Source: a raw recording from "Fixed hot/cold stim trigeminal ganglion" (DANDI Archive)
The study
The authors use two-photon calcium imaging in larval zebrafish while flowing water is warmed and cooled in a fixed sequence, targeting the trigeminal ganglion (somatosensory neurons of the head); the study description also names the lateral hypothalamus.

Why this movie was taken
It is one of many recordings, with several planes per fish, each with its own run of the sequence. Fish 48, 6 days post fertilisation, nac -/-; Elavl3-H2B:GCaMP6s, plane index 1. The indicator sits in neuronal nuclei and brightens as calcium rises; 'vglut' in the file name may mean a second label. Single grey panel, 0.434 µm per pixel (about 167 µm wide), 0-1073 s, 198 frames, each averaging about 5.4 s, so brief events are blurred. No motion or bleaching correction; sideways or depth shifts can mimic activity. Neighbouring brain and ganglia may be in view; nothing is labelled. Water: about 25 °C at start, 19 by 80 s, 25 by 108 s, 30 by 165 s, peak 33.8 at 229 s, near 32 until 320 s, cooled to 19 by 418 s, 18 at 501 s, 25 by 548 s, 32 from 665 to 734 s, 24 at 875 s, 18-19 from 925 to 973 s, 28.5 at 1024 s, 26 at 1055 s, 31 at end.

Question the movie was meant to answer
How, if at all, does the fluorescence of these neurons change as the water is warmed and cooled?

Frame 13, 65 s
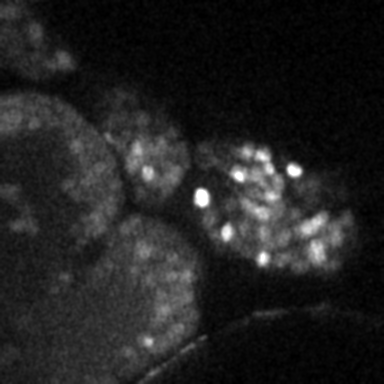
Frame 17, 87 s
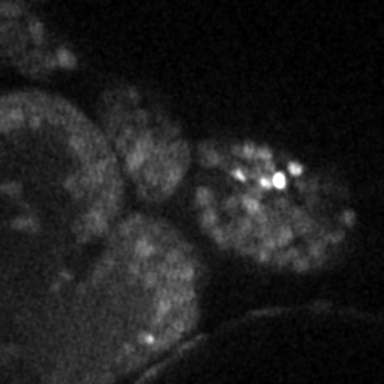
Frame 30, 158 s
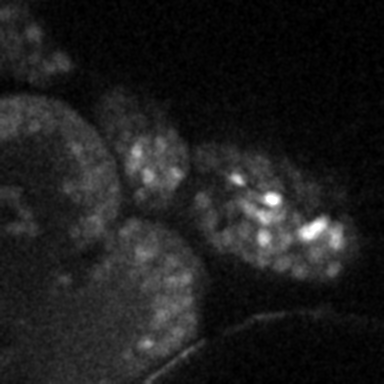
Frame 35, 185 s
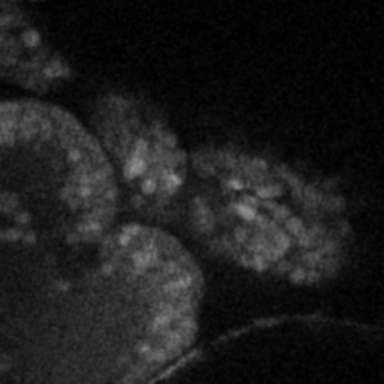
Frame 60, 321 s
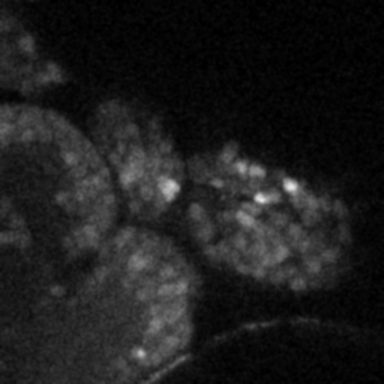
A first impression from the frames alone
One ensemble fires in twelve all-at-once bursts at 21-34 °C, during heating, cooling and steady warmth. Frames: largely the same central and far-end neurons rise within one 5.4 s frame at 65, 158, 212, 223, 283, 300, 654, 719, 746, 871, 1008 and 1073 s, then mostly clear in 5-20 s. No single threshold or direction of temperature change covers them. Established: many trigeminal neurons are mechanosensory, so self-movement or touch could drive a fixed ensemble. Inference: ganglion-intrinsic coupling between neighbours, or a sporadic irritant response, would look similar. In a thermal-stimulus dataset this ensemble could be mistaken for heat cells, because ten of twelve bursts fall above 27 °C.

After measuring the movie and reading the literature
Same head sensory neurons repeatedly flash together
In one larval zebrafish recording, about nine of the head's sensory neurons flashed together twelve times in 18 minutes, six times during fast warming and six times not; the tissue often shifts at those moments, but the movies cannot say whether movement, heat or the neurons themselves came first.

What could not be shown comes first. If these bursts report the larva's own movement, the tissue should jolt at bursts away from fast warming too. By displacement it does not reliably do so: over 18 such bursts in four recordings, eight rank at or below the local median (p 0.11). There is no tail record, paralysis or touch, so cause and direction are untested.

The flashes themselves are real. After registration, an unprompted count finds 11 of the 12 listed bursts above a shuffled null; the last frame falls short. About nine of 47 regions in the large ganglion form the core, joining at least 9 of 12 bursts. Twenty-five non-members stay nearly flat, so drift or refocusing did not produce the rises. Averaging 13 raw frames (5.4 s) cannot create several-fold rises in selected cells, but it can make firing spread over seconds look simultaneous: "all at once" means within 5.4 s. Display clipping makes the tallest peaks lower bounds.

Half of the bursts follow the stimulus. Six of 12 fall on heating ramps, and all six recur in the same frame of plane 3 in a separate run of the same fish, with fewer exact matches (4) in plane 4. The other six fall in warm steady or cooling water, or at 21 and 24 °C. Ensembles appear in three of five other movies, from two of three fish; plane 5 and fish 47 lack them. Fish 97 bursts at its own times, including in 25 °C water.

The jolt evidence is mixed. On ramps, displacement is locally high (22 bursts, mean rank 0.81), though warming could move the tissue and excite the cells independently. Brain images are also less alike than usual at off-ramp bursts (rank 0.79, 18 bursts), most clearly in fish 97, but brain activity or depth shifts could cause that.

I favour movement-driven somatosensory firing, often provoked by warming, at about 45%. A heat-nociceptor volley is close behind (30%), and coupling or efferent drive remains possible (15%), because a paper on paralysed larvae reports strong spontaneous trigeminal transients of unknown source. That paper is the nearest one opened. What remains new is a fixed set firing together repeatedly, partly locked to warming, in the recordings counted here. The key heat-swimming papers could not be opened, and no source paper was found.

The practical caution stands: 10 of 12 bursts lie above 27 °C, so a temperature regression could call these cells heat-responsive without asking what the fish was doing. Tail tracking against raw 2.4 Hz frames, then paralysis under the same ramps, would separate the accounts.

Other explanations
1. Heat-sensitive or nociceptive neurons fire on warming and may trigger movement (about 30%). For: ramp bursts are 6 of 12, 6 of 8 and 7 of 12 in fish 48 planes 1, 3 and 4 (p 7e-4, 3e-5, 6e-5); 10 of 12 main bursts are above 27 °C; fish 97 has 7 of 8 above 27 °C, p 0.006. Against: fish 97 is not ramp-enriched in a check (1 of 8, p 0.63); main bursts at 21 and 24 °C; plane 4 at 19.6 °C; fish 97 at 25 °C. Polymodal cells would combine this with the leading account.
2. Coupling within the ganglion, pattern generation or efferent drive (about 15%). For: the same cells each time; off-ramp bursts without a displacement jolt; strong spontaneous trigeminal transients in alpha-bungarotoxin-treated larvae (PMC10423815), which self-movement cannot explain. Against: image disturbance at off-ramp bursts. Not directly tested.
3. External mechanical event, such as valve, flow or bubble (about 8%). For: ramp timing with jolts. Against: main-movie bursts at 65, 283, 300 and 871 s have no counterpart at the same frame in planes 3 or 4. No flow log to test it.
4. Focus, registration or averaging artefact (under 2%). Against: non-members nearly flat.

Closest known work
Nearest opened: PMC10423815. Same: zebrafish trigeminal GCaMP6s, strong spontaneous transients in many recordings, source called unclear (pattern generator or efferent input suggested), mechanosensory trigeminal subtypes. Its caption for Figure 5B suggests traces of such neurons are plotted. Differs: 4-day larvae, paralysed with alpha-bungarotoxin, no temperature, and no fixed co-firing ensemble in the passages read. Left as new: repeated firing of one set in 11-12 events across a thermal run, with half locked to warming across separate runs of one fish.
PMC5499942 (passages): mechanosensory feedback enhances fast swimming; isl2b silencing includes trigeminal cells; recording Rohon-Beard cells during contraction is named as a future experiment.
PMC4179717 (passages): gating of a Rohon-Beard target during self-generated coiling; spinal, embryonic.
PMC5912907 (passages): trigeminal activation by irritants through TRPA1.
PMC8530527, PMC6947483 (search openings only): motor signals in lateral line.
PMC5985529 and PMC3893356 (heat-evoked swimming; TRPV1): not available, so they could hold a closer result.

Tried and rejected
- Depth or sideways shift as cause: rejected by flat non-members.
- Different cells each time: rejected.
- No thermal lock at all: rejected for 6 of 12 bursts.
- Displacement jolt at every burst: not supported. Whole-recording test favoured it (main 0 of 197 shifts; plane 3 p 0.02 and 0 of 197 in two areas; fish 97 p 0.01; plane 4 p 0.08), but the local, ramp-split test failed off-ramp. One plane 3 area showed no decorrelation effect (p 0.54).
- Loss of sharpness at bursts: not found.
- Fish 97 bursting at the main movie's frames: not above chance (1 of 8 exact, p 0.42; 3 of 8 within one frame, p 0.14).
- Limits: event lists, ROI ellipses and brain areas were chosen by hand after seeing data; a check used the main movie's temperatures for all recordings, and a check's ramp labels for fish 97 (3 ramp, 5 off) are looser than a check's; bursts within a recording are not independent, so pooled p values are optimistic.

